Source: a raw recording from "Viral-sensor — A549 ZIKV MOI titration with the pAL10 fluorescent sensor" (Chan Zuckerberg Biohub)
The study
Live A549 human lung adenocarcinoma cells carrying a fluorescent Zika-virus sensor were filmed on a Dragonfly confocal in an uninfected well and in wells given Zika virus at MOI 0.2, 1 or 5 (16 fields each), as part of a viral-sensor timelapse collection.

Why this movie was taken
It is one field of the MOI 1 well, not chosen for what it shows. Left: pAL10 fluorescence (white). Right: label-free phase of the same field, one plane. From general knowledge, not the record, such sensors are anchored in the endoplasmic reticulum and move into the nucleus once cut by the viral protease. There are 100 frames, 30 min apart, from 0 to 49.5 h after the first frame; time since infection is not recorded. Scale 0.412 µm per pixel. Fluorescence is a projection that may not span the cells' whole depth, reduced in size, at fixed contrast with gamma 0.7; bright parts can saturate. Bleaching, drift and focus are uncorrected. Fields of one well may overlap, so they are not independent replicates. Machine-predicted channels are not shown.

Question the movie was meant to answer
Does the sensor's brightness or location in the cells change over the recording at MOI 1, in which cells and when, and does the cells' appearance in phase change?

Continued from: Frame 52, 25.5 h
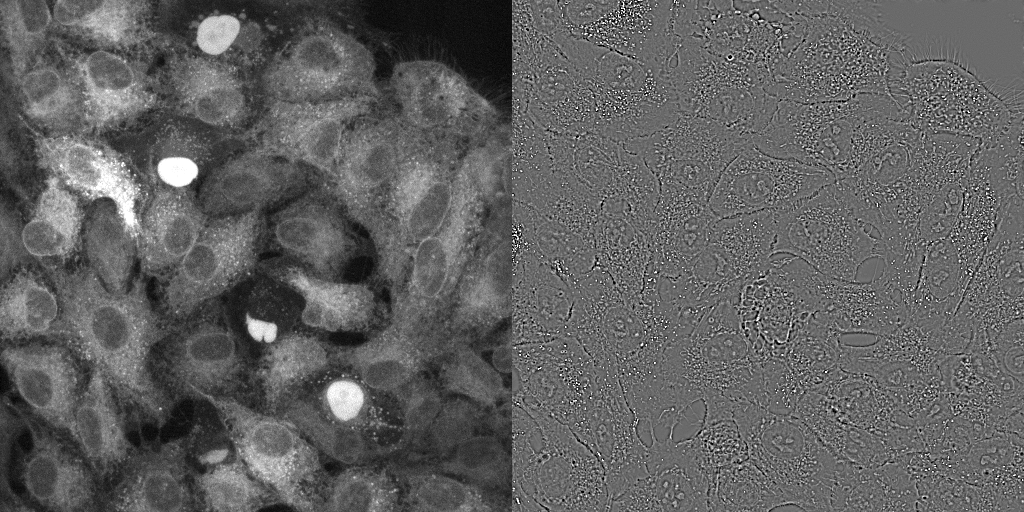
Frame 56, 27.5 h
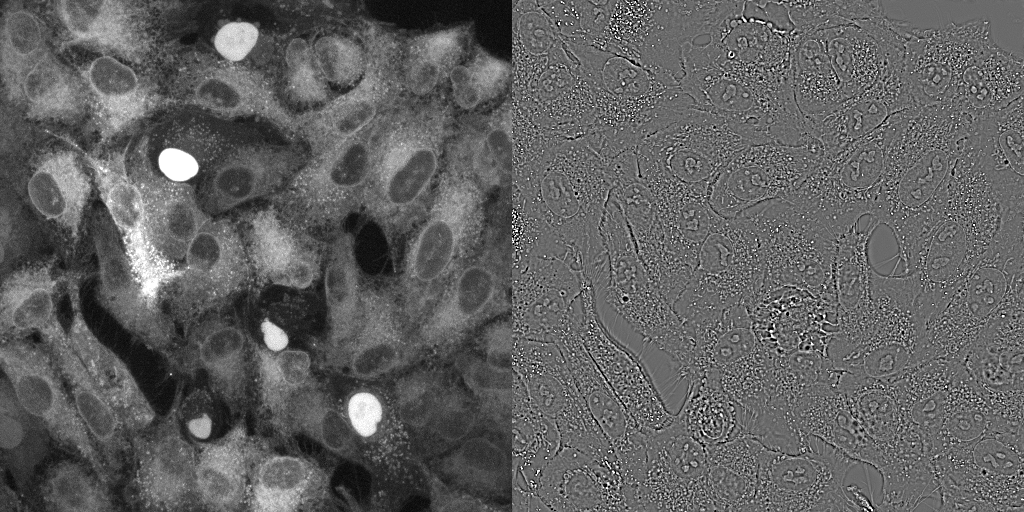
The infected-cell response deepens, while uncut cells keep dividing. The first responder is not simply collapsing: its dim cytoplasm spreads sideways at 26.5-27.0 h, then rounds again by 27.5 h with coarse, vacuole-like phase texture. Its nucleus goes from notched to a compact teardrop, so the deep notch was partly reversible, which favours pressure from neighbouring vacuoles or ER over irreversible fragmentation. The converted bottom cell, vacuolated for longer, also rounds into a compact, coarsely textured body by 27.5 h while retaining nuclear sensor. Both stay in place, so injury is likely but death is not shown.

Two upper-edge cells round and divide by 26.0 h; the four daughters respread quickly and mostly show rimmed, darker nuclei by 27.5 h. Both interior daughters born at 24.5 h also regain rimmed nuclei.

A left-hand cell retracts abruptly into a spindle after 27.0 h, opening a gap. The rimmed nucleus it had at 27.0 h is gone and only small sensor-free patches remain, which suggests entry into mitosis rather than sensor release. At the left edge a dim cell moves into view with a smoothly filled nucleus at 27.0-27.5 h, a likely conversion that began out of sight.

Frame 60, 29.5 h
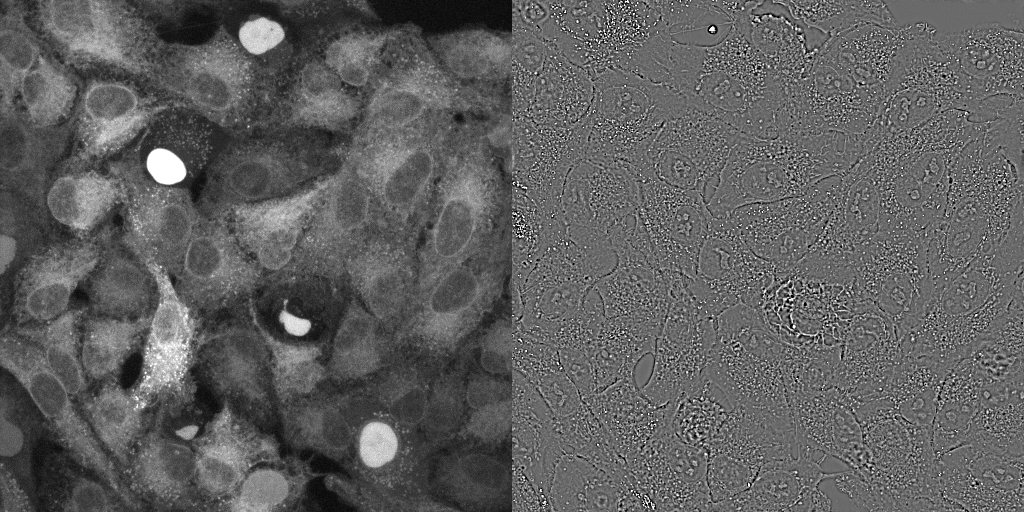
A new cell appears to join the virus response. At the bottom of the island, a nucleus still rimmed and darker than its ER at 27.5 h fills from about 28.5 h and is smoothly brighter than its cytoplasm by 29.5 h, consistent with protease-freed sensor being imported over roughly an hour or two. The filled nucleus at the left edge persists, which strengthens the case for conversion there, and a second comes into view above it, perhaps from a cell outside the field.

The first responder stays attached with coarse, vacuole-like phase texture, but its nucleus bends and draws out a thin projection by 29.0 h, probably under pressure from vacuoles or remodelled ER. The converted bottom cell's nucleus shrinks to a wedge, so its injury is advancing.

The retracting left-hand cell was probably entering mitosis: two round bodies lie there at 28.0 h and soon respread. They and the bright granular cell, which crawls in trailing a tail, nearly close the gap.

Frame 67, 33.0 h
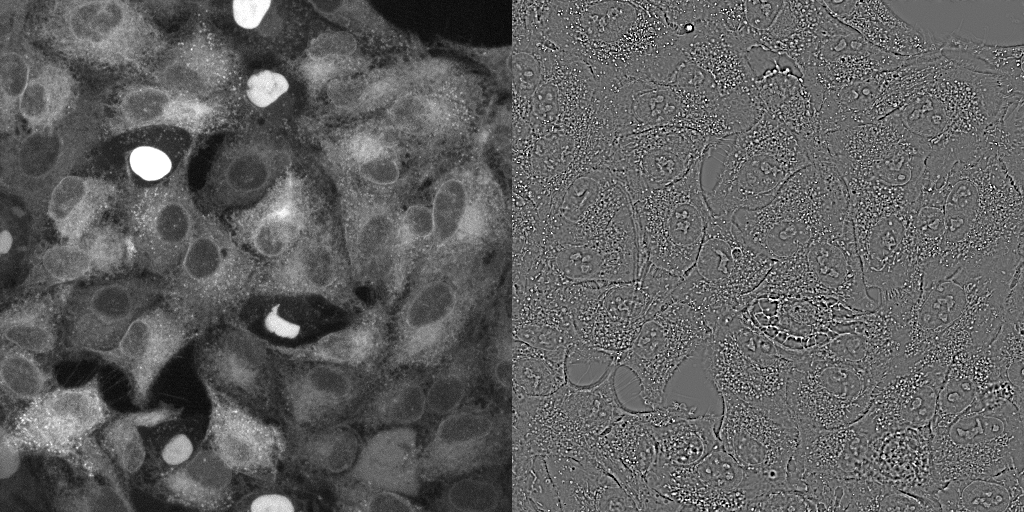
The virus response now includes loss of nuclear containment, first transient and then lasting, in the converted neighbour of the first responder, which has drifted to the lower right. At 30.0 h its nuclear signal falls to about half its 29.0 h level while its cytoplasm brightens by about 60%. By 31.5 h most of the sensor is back in the nucleus and the cytoplasm is dim again. A nuclear envelope rupture that reseals, followed by re-import, fits this best; a lapse in nuclear import is possible. By 32.5 h the signal has spread through a larger, evenly lit body, with no distinct nucleus at 33.0 h, and the phase texture coarsens. A second rupture or virus-induced injury is plausible; mitotic breakdown remains possible, though I see no clear chromosome-shaped exclusion.

The first responder stretches out, ringed by vacuole-like compartments, and its nucleus stays crescent-shaped. The other vacuolated cell's wedge-shaped nucleus re-expands to an oval as the cell spreads, so my earlier reading of steadily advancing injury was too strong.

Another bright nucleus enters at the top edge, probably a cell converted outside the view. Elsewhere, the granular bright cell retracts its tail and migrates left, helping open gaps, while its nucleus stays dimmer than its ER. A right-hand interior cell contracts at 31.0 h and has probably divided by 32.0 h. Most neighbours remain uncut.

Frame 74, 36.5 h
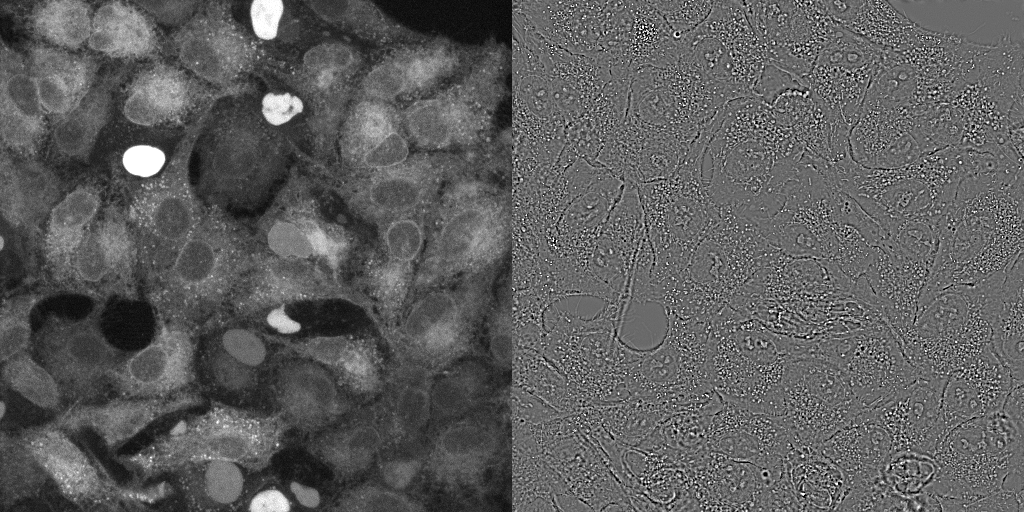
The virus response reaches more cells while an earlier converted one probably dies. In the dim cell just left of and below the first responder, freed sensor makes the nucleus distinctly brighter than its cytoplasm by 35.0-35.5 h. The bright interior cell above it follows: its nucleus, rimmed and darker than the adjacent ER at 33.0 h, is smoothly filled by 36.0 h. A bottom nucleus also brightens by about 35.0 h, fitting further staggered NS2B-NS3 activity.

The lower-right cell that lost nuclear containment rounds by 34.0-35.0 h, then collapses into a dim, lumpy remnant by 36.5 h. It leaves no daughters, so virus-induced death now fits better than the mitosis I kept open.

The first responder stays spread and vacuolated, its nucleus pushed to one end; the converted upper-edge nucleus becomes more lobed. A bottom converted nucleus shrinks as its cell is squeezed between neighbours. Many nuclei remain rimmed, and one uncut upper-left cell has probably divided by 35.0 h.

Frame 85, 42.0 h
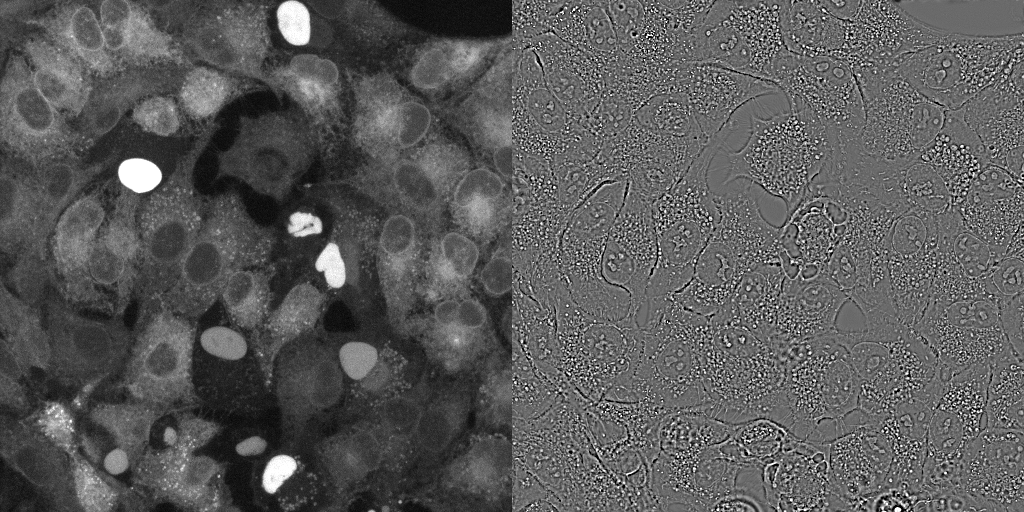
The first responder now dies, probably from its infection. It still holds cleaved sensor in its end-placed nucleus through 38.0 h, but by 38.5 h the nuclear signal is replaced by an even haze through its body, consistent with nuclear envelope rupture. By 39.0 h it has shrunk to a compact bright body, and by 39.5 h that body is gone and only coarse granular debris remains. The earlier lower-right death follows a similar path, its remnant condensing and fragmenting by 39.0 h.

The interior cell converted by 36.0 h keeps cleaving sensor: its nucleus brightens while its ER fades. The lobed-nucleus cell from the upper edge slides downward and is coarsely vacuolated by 42.0 h, as the first responder was. Right of centre, another nucleus fills by 38.5 h and stays brighter than its cytoplasm, a likely new conversion.

Uncut cells still divide. Two right-hand neighbours round with sensor-free centres at 37.5 and 38.0 h, and their four daughters have rimmed nuclei by 39.0 h. The cell beside the dead responder rounds on long retraction fibres at 39.5 h and is two by 40.5 h, and another divides at the upper left by 42.0 h. The large dim cell contracts around a dark centre, perhaps entering mitosis.

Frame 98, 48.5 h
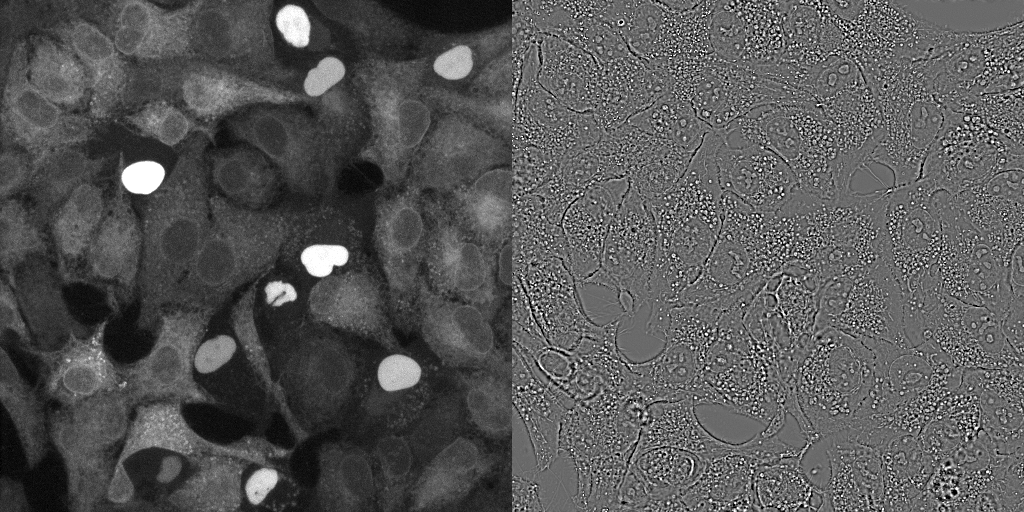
The virus response reaches two more cells almost together, while an injured converted cell probably dies. In two neighbours near the upper right edge, nuclei that were rimmed or indistinct at 42.0 h are smoothly filled by 43.0-43.5 h and keep brightening to 48.5 h as the surrounding ER dims, fitting protease release and nuclear import. The nucleus right of centre that filled by 38.5 h also brightens.

At the bottom, a vacuolated cell's small nuclear signal fades through 45.0 h and is gone by 46.5 h; a compact, refractile clump near there at 48.5 h is probably its remnant. This is probably the cell that once carried bright clumps, coarse in texture since 18.5 h, so vacuolation can last about a day before containment fails. A converted neighbour migrates left, still coarsely textured. The lobed-nucleus cell moves downward, still vacuolated and containing its sensor.

The large dim contracted cell was indeed in mitosis: it is two by 43.0 h, with rimmed, dark daughter nuclei by 45.0 h. Many cells remain uncut, so the response stays patchy.

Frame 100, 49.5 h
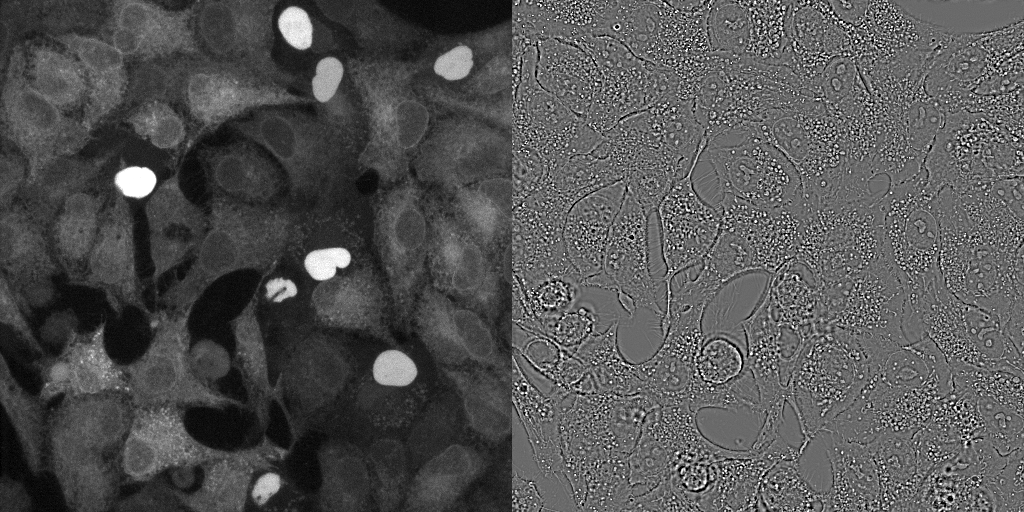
The virus response ends with another converted cell losing nuclear containment. In the dim cell below and left of the notched nucleus, freed sensor is confined to an oval nucleus at 48.5 h. By 49.0 h the nucleus is angular and shrunken, the cytoplasm is hazy, and large blebs bulge from the cell's margin in phase; by 49.5 h the cell is a rounded, evenly lit body beside a gap crossed by retraction fibres. Blebbing around a shrinking nucleus favours death over mitosis, although recording stops before the outcome. A vacuolated bottom cell also rounds and its nuclear signal disperses, probably the same process. The blebbing cell showed no coarse vacuolation at 48.5 h, so long vacuolation is not the only route to this end.

Uncut cells still cycle: a dim interior cell replaces its rimmed nucleus with a small, irregular sensor-free centre, probably condensed chromosomes, and a left-edge cell rounds and is probably two by 49.5 h.

Over the recording, nuclear sensor appeared cell by cell from about 15 h, often lasting many hours before injury, while most neighbours stayed uncut. In uninfected fields filmed the same way, no nucleus stayed filled, so infection is the likely cause, though viral protein was not stained.

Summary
These A549 cells keep pAL10 in the ER until, probably, Zika's NS2B-NS3 protease cuts its tether and the fluorescent part enters the nucleus. Through about 14 h most nuclei are rimmed and dark, showing the sensor uncut while cells migrate and divide, filling the open space. The filled-in look of compact daughters was transient.

From 15-16.5 h the first few cells, all dim and low in the island, fill their nuclei. Others follow by about 19 h, near 29 h, at 35-38.5 h and at 43 h. Nuclear signal often intensifies for hours as the ER dims, fitting continued cleavage and import, while many neighbours remain uncut and keep dividing.

Injury follows in some converted cells. A clump-bearing bottom cell is vacuolated from 18.5 h and probably loses its nuclear sensor by 46.5 h. The first responder becomes vacuolated from 23 h, loses nuclear containment by 38.5 h and is debris by 39.5 h. Its converted neighbour leaks at 30 h, recovers by 31.5 h, loses containment at 32.5 h and collapses by 36.5 h. At 49.5 h two more converted cells round up with dispersed sensor, one after blebbing. Staggered onset probably reflects differences in infection time, replication or host defence.

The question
Largely answered for this field. The sensor's location and local brightness clearly change, but only in a minority of cells. Nuclei are rimmed and darker than their ER at 0 and 10.5 h; several are brighter than their cytoplasm at 21 and 29.5 h, and more at 49.5 h, with the surrounding ER strongly dimmed. Phase changes mainly in some converted cells: coarse, vacuole-like texture (from 18.5 h), then rounding or blebbing (49-49.5 h).

Three uninfected fields, judged by the same criterion, had no nucleus that stayed filled for 3 h, whereas this field had at least a dozen and an MOI 5 field also filled many. Infection is therefore the likely cause, though viral protein was not stained. Infection time is unknown, and nuclear saturation limits quantification. Typical cell brightness fell by about 45% here and by about 30% in two uninfected fields, so much of the general dimming is not specific to infection.

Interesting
1. I saw no clear division in a converted cell, while uncut neighbours divided repeatedly. Infection may arrest the cycle, or non-dividing cells may convert more readily. Confidence is moderate to low, because few cells converted. Tracking lineages with a FUCCI reporter, compared with uninfected cells, would test this.

2. Loss of nuclear containment took different routes. The first responder's nucleus was indented, partly recovered, then failed about 15 h after vacuoles appeared; the clump-bearing cell stayed vacuolated for about a day; the neighbour leaked and recovered before its final loss, without earlier coarse vacuoles; and one cell blebbed within half an hour. Zika's ER-derived vacuoles can precede paraptosis-like death (PMC6971992), but vacuoles do not look necessary or sufficient here. I am fairly sure of the sequences but unsure of the mechanism. ER and lamin markers, a membrane-permeability dye and caspase inhibition could separate envelope rupture and repair from programmed death.

3. Many cells stayed uncut to 49.5 h, while two neighbours converted together at 43 h. Type I interferon strongly restricts Zika virus in A549 cells (PMC7290589), so it may protect some of them, and the pair could be sisters or infected from a common source. The patchiness is clear, but its cause is a guess. JAK inhibition, lineage tracing and end-point NS3 staining would test these ideas and reveal infected cells missed by the sensor.

